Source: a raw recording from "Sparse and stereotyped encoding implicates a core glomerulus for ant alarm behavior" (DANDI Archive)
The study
The authors image odour-evoked calcium responses in the antennal lobe, the brain's first smell centre, of living clonal raider ants (Ooceraea biroi). They ask how alarm pheromones are represented across its glomeruli and how alike this is between individuals.

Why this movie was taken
It is one of many recordings, from the general odorant experiment; other recordings used alarm pheromones, and paraffin oil was the negative control. A 55-day-old adult worker expresses GCaMP6s in olfactory sensory neurons (ObirOrco-QF2, 15xQUAS-GCaMP6s; the line also carries ie1-DsRed). Right antennal lobe; up is lateral, right is anterior, though the picture may be rotated or mirrored. 48% ethanol is given from 2.3 to 7.3 s. Left: fluorescence, brighter with calcium, dim planes boosted. Right: rise over the first two volumes, black 0% or less to white +150%; falls are not shown, and movement or depth drift can cause speckle, patches or bright edges. Two-photon, 40 volumes, about 1.2 s apart, 0 to 47.18 s. Maximum projection of 8 of 33 planes, 15 µm apart (depths 35-140 µm), so depth is lost and glomeruli may overlap. Sideways movement was corrected, bleaching was not. Pixels 0.385 µm. Not chosen for what it shows; it may be uneventful.

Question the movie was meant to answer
Does fluorescence in the antennal lobe change around the ethanol presentation, and if so where, when and for how long?

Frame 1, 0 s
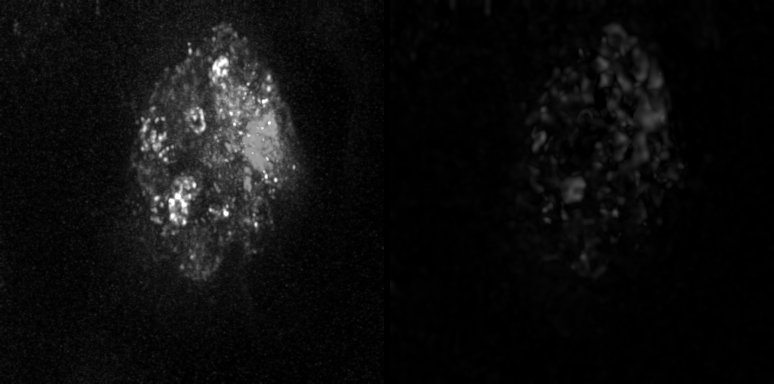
The antennal lobe is at rest, two seconds before ethanol, so this frame shows its baseline. Olfactory sensory neurons in the antenna send axons through the antennal nerve into this lobe. In insects generally, neurons sharing a receptor converge on the same glomerulus, where they synapse onto projection and local neurons; clonal raider ants have about 500 glomeruli. GCaMP6s is driven by Orco, the co-receptor needed by most odorant receptors, so the signal reports calcium in sensory axons and terminals, not in the neurons they drive. An odour that opens receptor channels makes the axons fire, and calcium enters their terminals; ethanol will test which glomeruli, if any, receive such input.

Resting fluorescence already outlines an oval neuropil. Small rings and clusters of bright spots are probably terminals lining individual glomeruli, while the broad, even patch near one edge could be a densely innervated glomerulus or incoming axons. This brightness mixes indicator expression with resting calcium, so it does not identify active cells. The faint patches in the rise map cannot be ethanol responses: this volume belongs to its own baseline, so they show spontaneous fluctuation, slight tissue movement or noise, the level a real response must exceed.

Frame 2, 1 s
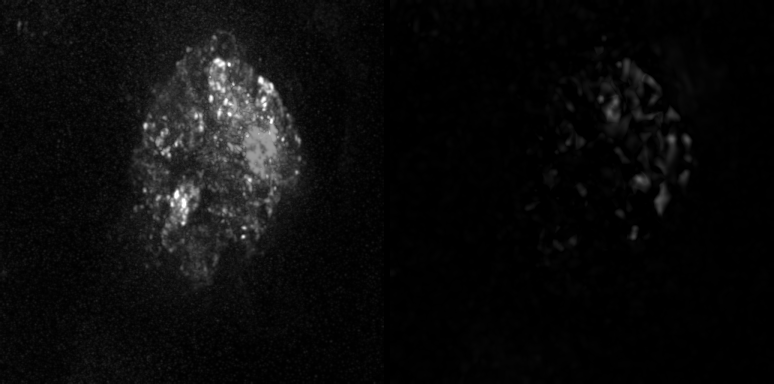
The antennal lobe is still unstimulated, so ethanol cannot explain the changes since the first volume. The brain has probably shifted within the living ant: the tip of the lobe sits slightly lower, the small ring of terminals near the middle has broken into scattered spots, and a new row of bright spots lines the lobe's margin above the broad, even patch. Sensory terminals do not rearrange within a second. With planes 15 µm apart, a small shift in depth, perhaps from muscle contraction or haemolymph pumping, would cut different parts of the same glomeruli. Spontaneous firing could add local calcium changes, but it would not readily explain such a widespread change in pattern.

The weak rises have moved to other places because these two volumes form the baseline, so tissue above average in one falls below it in the other. That baseline therefore probably mixes two tissue positions; a convincing ethanol response must be stronger, fill a glomerulus and follow odour timing.

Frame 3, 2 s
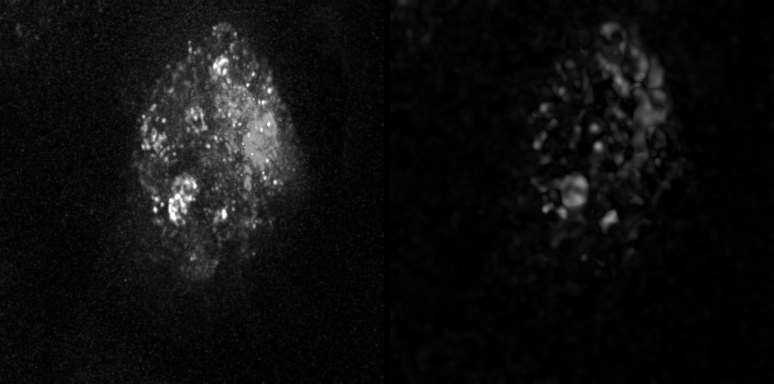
Ethanol is only just arriving: this volume starts about 0.1 s after the nominal onset, and vapour must still reach the antenna and open receptor channels before calcium builds up in the terminals. Most of the change therefore probably still comes from the brain moving. The tip of the lobe has risen again, the small central ring of terminals is whole once more and the row of bright spots beside the broad patch has thinned, while the weak rise along that margin forms a band crossing many structures, as expected if the lobe has shifted against its mixed baseline.

The strongest rise, about 40%, fills a compact, round area like a single glomerulus in the bright cluster of terminals farthest from that margin; a smaller patch brightens nearby. The same glomerulus already stood about 20% above baseline at 0 s and lost that rise when the brain moved at 1 s, so tissue returning to a sampled plane probably explains it better than ethanol. If calcium is responsible, the rise should persist or grow there while ethanol flows.

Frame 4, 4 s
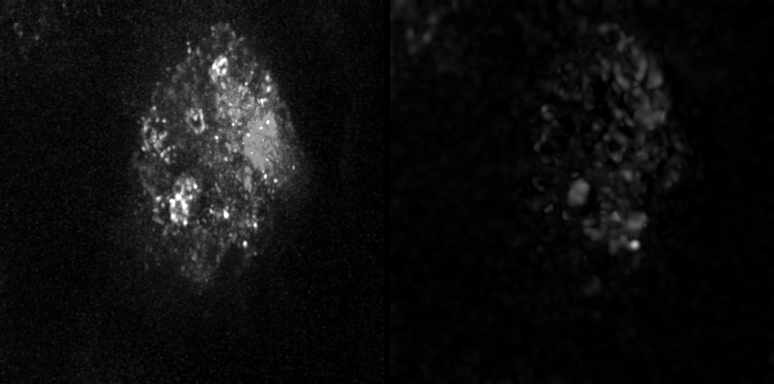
Ethanol has now been flowing for about 1.3 s, yet the antennal lobe shows no broad activation. The glomerulus-sized rise in the bright terminal cluster persists, but it is smaller and weaker than before. Sensory axons under continuing odour would usually hold or build calcium over this time, so this weakens the case for an ethanol response there; GCaMP6s also decays slowly enough that part of an earlier rise could linger. A small, faint rise has also begun beside the broad, even patch, on its side away from the tip, at a time that would suit terminals starting to respond.

Between the cluster and the lobe's end opposite the tip, a new group of rises is more conspicuous: a patch about the size of a small glomerulus, and beside it a compact, stronger spot that matches a newly bright punctum in the fluorescence. The timing would suit calcium there too, but a single punctum could equally be an axon bouton carried into a sampled plane. Faint rises also appear in tissue well outside the lobe, which favours some continuing movement. Persistence in the next volumes will be the test.

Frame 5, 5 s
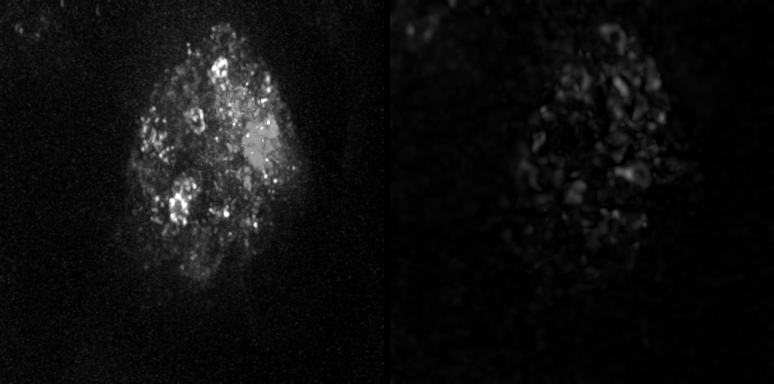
The antennal lobe is now about 2.5 s into the ethanol pulse, and the most conspicuous early candidates are fading rather than building. The strong punctum near the end opposite the tip has vanished from both the fluorescence and the rise map within one volume, and the patch beside it has nearly gone. GCaMP6s usually takes longer than this to lose such a large signal, so a bouton or axon fragment probably passed through a sampled plane; this argues against sensory firing there. In the bright terminal cluster, the compact rise remains in the same glomerulus but has weakened again, as a fading spontaneous event or a settling depth shift would.

The faint rise beside the broad, even patch, on its side away from the tip, has instead grown into a small wedge joined to a faint ring, perhaps terminals around one glomerulus. Two successive gains during odour suit building calcium, but the rise is still modest and weak rises elsewhere have rearranged, so slight movement remains possible.

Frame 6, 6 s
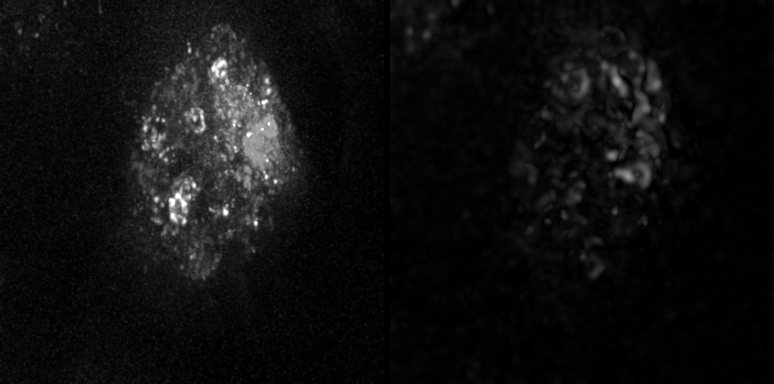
Sensory terminals beside the broad, even patch are probably responding to the odour, about 3.7 s into the pulse. The wedge and ring that were faint one volume ago have strengthened in place, and the ring's outer arc has filled in. A compact spot has appeared next to them. Persistence and growth during odour are what building calcium predicts, and in a repeat ethanol trial and an isopropanol trial from this same ant (recordings 15991473 and 15991671) the same structure also rises over these seconds. A chance depth shift would not readily repeat so closely.

Movement still contributes: puncta outside the lobe have brightened since ethanol began, and they do so in those two trials as well, so the brain may shift slightly when the odour arrives. Elongated rises along the margin and between it and the tip have strengthened too, as has a curved one across the lobe, on the opposite side from the broad patch; several glomeruli may be gaining calcium together. Meanwhile the earlier candidate in the bright terminal cluster keeps fading despite continuing ethanol, which further weakens it.

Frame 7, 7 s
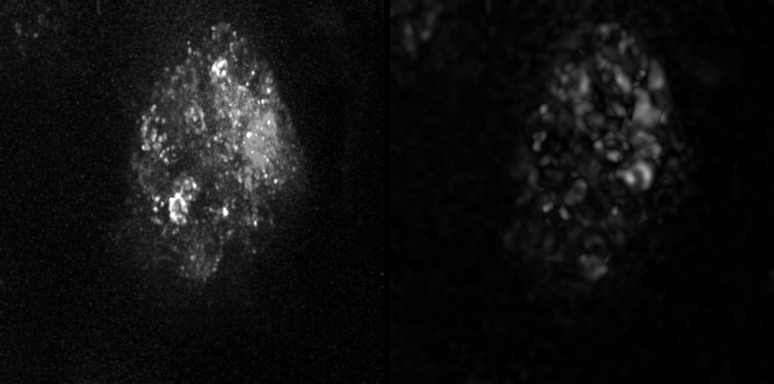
The terminals around the glomerulus beside the broad, even patch have brightened again, continuing a climb that began at 4 s; its rise now averages about 46%. This volume starts just as ethanol nominally ends, and calcium accumulating through the pulse would produce that steady gain. The outer arc gained most. Between the two flanks, a brightly labelled streak hardly changes, so the dark centre is well-labelled tissue responding less, perhaps axons or part of a neighbouring glomerulus, rather than a core without sensory input. Closer to the tip, the elongated rise along the margin has widened into a smooth wedge over the edge of the densely labelled region.

Weaker rises have grown in step across much of the lobe, including the curved one on the side away from the broad patch and another at the far end. The repeat ethanol and isopropanol trials from this ant show gains in the same places at this time, so part of this modest, widespread rise is probably odour input to several glomeruli. Movement can still add to it: the small central ring of terminals has broken into spots. Because isopropanol gives a similar pattern, the response need not be selective for ethanol.

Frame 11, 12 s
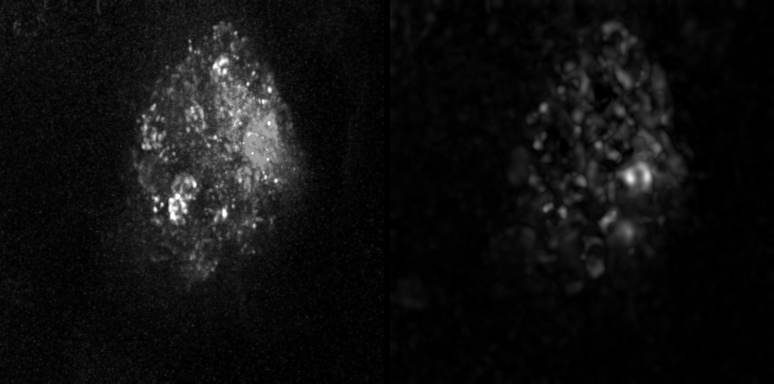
The glomerulus beside the broad, even patch has kept its raised signal for about 5 s after ethanol nominally ended. Its rise peaked at 8 s, near 55%, eased to about 49% by 11 s, then jumped to about 65% in this one volume. The slow easing suits sensory terminals clearing calcium, though slowly for GCaMP6s; the axons may still be firing, perhaps because ethanol lingers around the antenna. The same slow persistence follows the pulse in this ant's repeat ethanol trial, so it need not mean that the tissue has settled at a new depth.

The jump is less likely to be calcium from ethanol, because tissue toward the margin and toward the end opposite the tip brightened in the same volume, including a diffuse rise that had been faint since 8 s. A brief movement could do this. The wedge along the margin eased from 8 to 11 s, then lost much of its signal in one volume, which also fits a shift. The curved rise across the lobe has declined steadily since 8 s, as a response after odour would.

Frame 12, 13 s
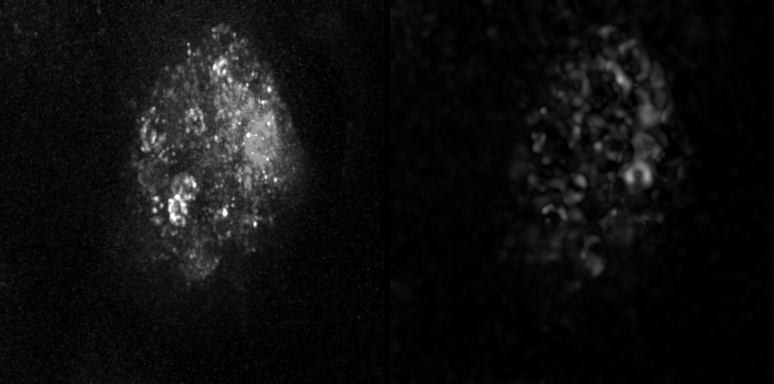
The sensory terminals of the glomerulus beside the broad, even patch have come down from the 12 s jump to a rise of about 44%, slightly below their level at 11 s. The jump was therefore a one-volume excursion on a slow decline, as calcium clearing from the terminals would give, some 6 s after ethanol nominally ended. The two bright flanks have also merged into a continuous horseshoe around the dark centre; a slightly different slice through the same glomerulus might look like this.

The diffuse rise between this glomerulus and the end opposite the tip has almost vanished within one volume, too fast for GCaMP6s to decay comfortably, so it was probably not a late response. Meanwhile, a smooth rise has reappeared over the tip side of the densely labelled region, and an elongated one nearer the tip has strengthened. Such abrupt exchanges fit tissue moving through sampled planes. The horseshoe's slow course through these changes sets it apart and keeps it the strongest candidate for an odour response.

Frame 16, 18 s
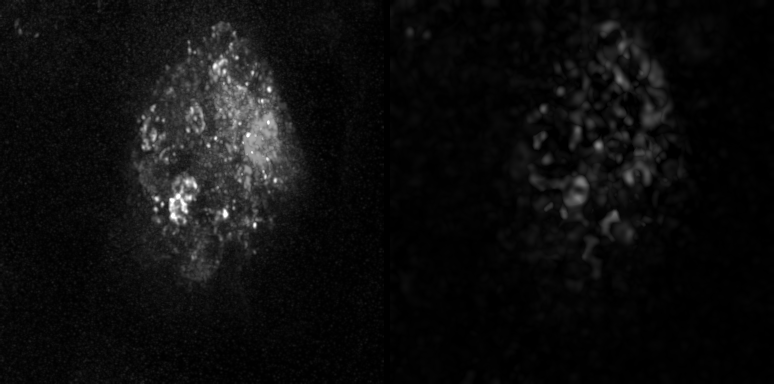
The sensory terminals of the horseshoe glomerulus beside the broad, even patch are still losing signal gradually, from a rise of about 35% at 15 s to 24% at 18 s, nearly 11 s after ethanol nominally ended. That is less than half the level at 8 s. Such a decline is what clearing calcium would produce, and it is similarly slow in this ant's repeat ethanol and isopropanol trials. The last step was a little steeper, and the small central ring of terminals became crisp with it, so slight movement may add to the loss. The curved rise across the lobe and several weaker ones have faded over the same seconds.

Other terminals gained as the horseshoe dimmed. In the bright cluster, two facing spots strengthened from 16 s and joined into an almost complete ring around one glomerulus. Toward the end opposite the tip, a streak present since 15 s became an arc with a diffuse round patch beside it. Late spontaneous firing is possible, but such rises so long after ethanol more probably reflect different slices through glomeruli.

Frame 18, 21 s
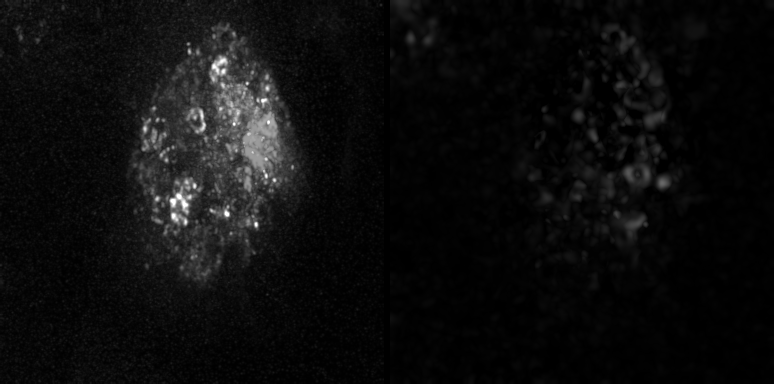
The antennal lobe has probably moved in depth again, about 13 s after ethanol nominally ended. The two-spot rise in the bright terminal cluster was still strong at 19 s, then fell by two-thirds in one volume, too fast for comfortable GCaMP6s decay. Over the same step, the terminals near the tip became a bright ring, the small central ring changed to a crisp hook, and puncta outside the lobe gained signal. One shift of the brain explains all of these better than separate changes in firing, and it weakens the idea of late activity in the cluster.

The horseshoe beside the broad, even patch closed into a ring by 19 s and kept a weak rise, about 21%, through the shift. Its changing outline fits a different slice through the glomerulus, while its overall level continues the slow decline expected of calcium clearing from its terminals. A compact round rise next to it, toward the margin, strengthened from a faint trace and could be a neighbouring glomerulus entering a plane.

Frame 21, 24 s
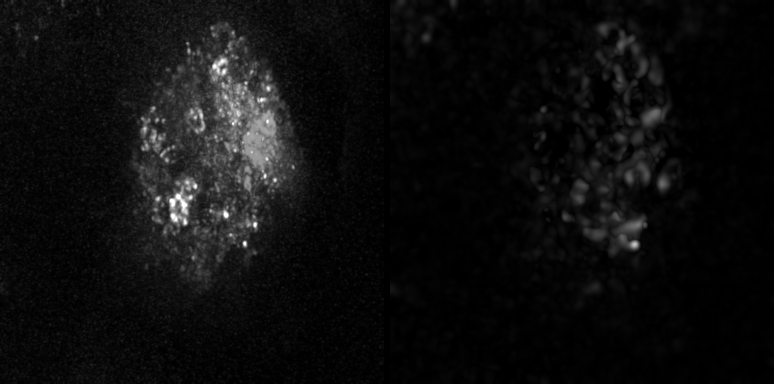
A patch of sensory terminals near the end of the lobe opposite the tip brightened abruptly by 22 s, about 15 s after ethanol nominally ended. A punctum appeared there in the fluorescence too, and the smooth rise around it spread across neighbouring, glomerulus-sized areas by 23 s. By 24 s the punctum had weakened while the surrounding rise largely held. This is the same punctum and patch that flashed for a single volume at 4 s, so the brain has probably returned to a depth that brings these boutons into a sampled plane, and this time stayed near it. A spontaneous burst of calcium remains possible, but the delay makes a direct ethanol response unlikely.

The brain probably still shifted a little: the ring beside the broad, even patch reopened into two flanks, and by 24 s many weak rises had spread through the lobe, the wedge along the margin had strengthened and puncta outside it had dimmed. The horseshoe's level stays near 20%, with no new gain. The round rise next to it persisted and gained a faint outline, which fits a glomerulus being sliced differently.

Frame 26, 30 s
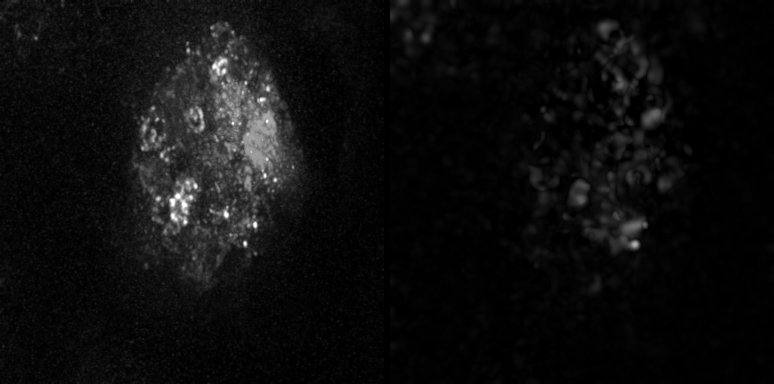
The sensory terminals of the horseshoe glomerulus have lost most of their raised signal, some 20 s after ethanol nominally ended: the rise is about 14%, a quarter of its level at 8 s. The shape held through 27 s, then blurred and broke into faint fragments by 30 s, while the round rise beside it weakened too. The level has fallen gradually since odour offset, as slowly clearing calcium would, so this is better read as the tail of that decline than as a separate late loss; drift may have helped blur the shape.

In the bright terminal cluster, a two-lobed, glomerulus-sized rise built up to about 27 s, held to 29 s, then eased. Spontaneous firing could do this, but signal came and went in this cluster before, so tissue returning to a sampled plane is as likely. The patch opposite the tip stayed bright while its punctum dimmed and then recovered, which argues against a single fading burst there. The wedge along the margin persists, showing that parts of the lobe probably remain offset from baseline.

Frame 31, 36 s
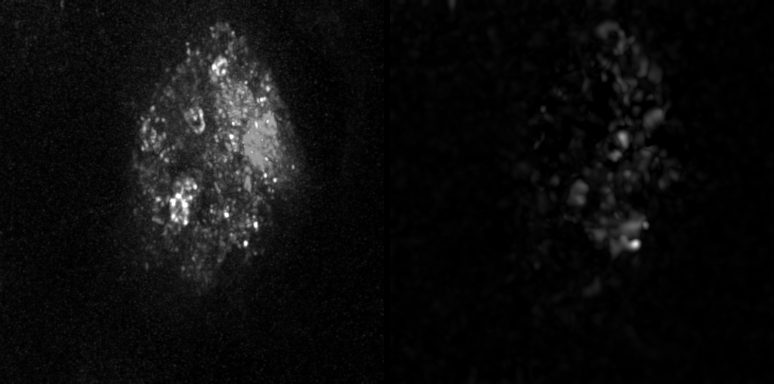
Sensory terminals on the inner side of the broad, even patch show a new rise, but it begins about 26 s after ethanol nominally ended, so a direct odour response is unlikely. It appeared within one volume at 34 s, peaked at 35 s and eased slightly by 36 s, with a smaller spot beside it and brighter puncta at the same place in the fluorescence. A spontaneous burst in these axons could look like this. However, the brain probably also moved: the small central ring became a hook, the terminals near the opposite margin lost their ring shape, and puncta outside the lobe largely disappeared over the same few volumes. Boutons entering a sampled plane are therefore at least as likely.

The horseshoe glomerulus has not recovered. The patch opposite the tip persists and its punctum is brighter, while the two-lobed rise in the bright cluster dimmed and partly returned. These late, independent changes show how much signal can shift here without odour, but they do not bear directly on the earlier rise and slow fall of the horseshoe.

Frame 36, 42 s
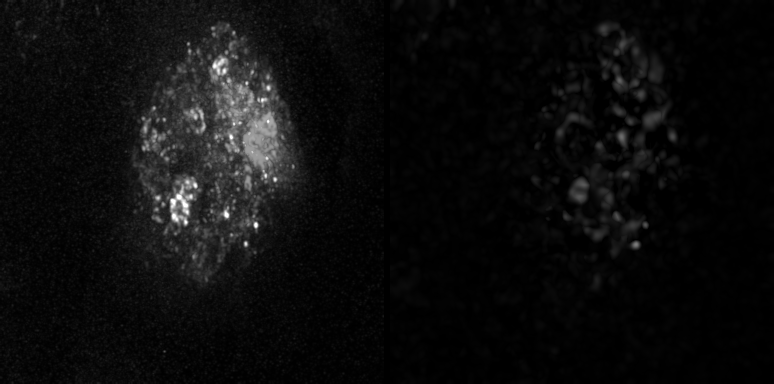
Sensory terminals inside the broad, even patch have lost much of their late rise, more than 30 s after ethanol nominally ended. Their signal stayed compact through 38 s, then weakened by 39 s into a faint ring with one brighter side. Calcium clearing after a spontaneous burst could take about this long, but the change from a solid spot to an outline also fits a different slice through one glomerulus. The punctum opposite the tip and the patch around it faded more gradually, again compatible with either slow clearance or drift.

The brain was probably still moving at the end of this interval: a faint, wide arc appeared around the small central ring within one volume at 42 s, while that ring's hook became less crisp. The two-lobed rise in the bright cluster strengthened to 39 s, then eased but persisted, and the horseshoe did not return. Terminals thus keep changing independently, with nothing tied to ethanol.

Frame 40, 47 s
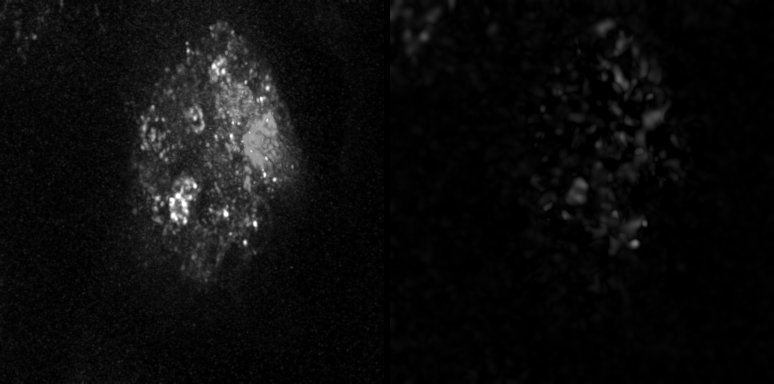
The antennal lobe ends the recording, about 40 s after ethanol nominally stopped, with the earlier odour-timed rises gone and some sensory terminals still fluctuating. In the bright terminal cluster, the two-lobed rise strengthened to about 45-46 s, then weakened by 47 s in the same place. Spontaneous firing could do this, but so could a glomerulus drifting through a sampled plane. The wide arc around the small central ring was gone by 44 s, so it was only a transient.

In the last volume, puncta well outside the lobe brightened sharply and many rises within it weakened, although the lobe's own resting pattern changed little; a small shift is possible. The wedge along the margin persisted and may reflect a lasting offset from the two-volume baseline. Overall, the horseshoe glomerulus gives the best evidence of odour input: it rose during ethanol, declined slowly afterwards and has returned close to baseline. The curved rise across the lobe and weaker ones at the far end followed a similar course. All recur in this ant's repeat ethanol trial and in its isopropanol trial, so they are probably odour-evoked but not shown to be specific to ethanol.

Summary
Odorant receptor neurons in the ant's antenna send axons to antennal lobe glomeruli, where GCaMP6s reports calcium in their terminals. Before ethanol (0-1 s), the resting pattern already changed within one volume, probably because the brain moved. Early rises in the bright terminal cluster and opposite the lobe's tip faded during the pulse (2.3-7.3 s). Terminals beside the broad, even patch began to brighten at 4-5 s, reached about 55% by 8 s and outlined a horseshoe-shaped glomerulus. Weaker rises grew in step across much of the lobe, including a curved one on the side away from the broad patch and another at the far end. After a one-volume jump at 12 s, the horseshoe declined slowly, below half its 8 s level by about 18 s and to about 14% by 30 s. Later rises had no link to odour: opposite the tip from 22 s, where the same punctum had flashed at 4 s, inside the broad patch at 34-35 s, and repeatedly in the bright cluster. Another clear depth shift came between 19 and 21 s.

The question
Yes, fluorescence probably changes with the odour, but not all changes do. The best case is the horseshoe glomerulus: faint at 4-5 s, growing to 8 s, high until 12 s, fading over the next 20 s and near baseline at 47 s. A modest rise across several other regions followed a similar course, strongest at 7-12 s and largely gone by 21 s; no strong broad activation occurred. A repeat ethanol trial and an isopropanol trial from this ant (15991473 and 15991671) show the same horseshoe with similar onset and decay, and similar maps at these times, though not later. That repeatability is hard to explain by chance drift, and ethanol is among the odorants reported to evoke robust responses in this line (PMC11265976). Isopropanol's similar pattern means the response is not shown to be ethanol-specific. Puncta outside the lobe also brightened at odour onset in all three trials, so odour-linked movement may add to the weaker rises, and no paraffin oil trial was compared.

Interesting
First, the horseshoe's dark centre overlies a brightly labelled streak whose fluorescence barely changes while the flanks brighten. It is therefore not a core lacking label; it could be axons or part of another glomerulus. I am confident of the contrast, not of the identity. Finely spaced planes and single-axon labelling would test it.

Second, one spot in the bright cluster rose repeatedly, at 0, 2, 19, 27-29 and 45-46 s, and it also fluctuates without regard to odour in the isopropanol trial. A neighbouring part of the cluster tends to rise with it, and it tends to dim when puncta outside the lobe brighten. I favour movement, moderately. Long odour-free recordings with a calcium-insensitive marker in the same axons would separate this from spontaneous firing.

Third, the horseshoe's signal outlasts the 5 s pulse, decaying over more than 10 s in all three trials, which is slow for GCaMP6s alone. Lingering vapour or continued firing of the sensory axons could explain it. Measuring odour concentration at the antenna while recording the sensory neurons would test this.

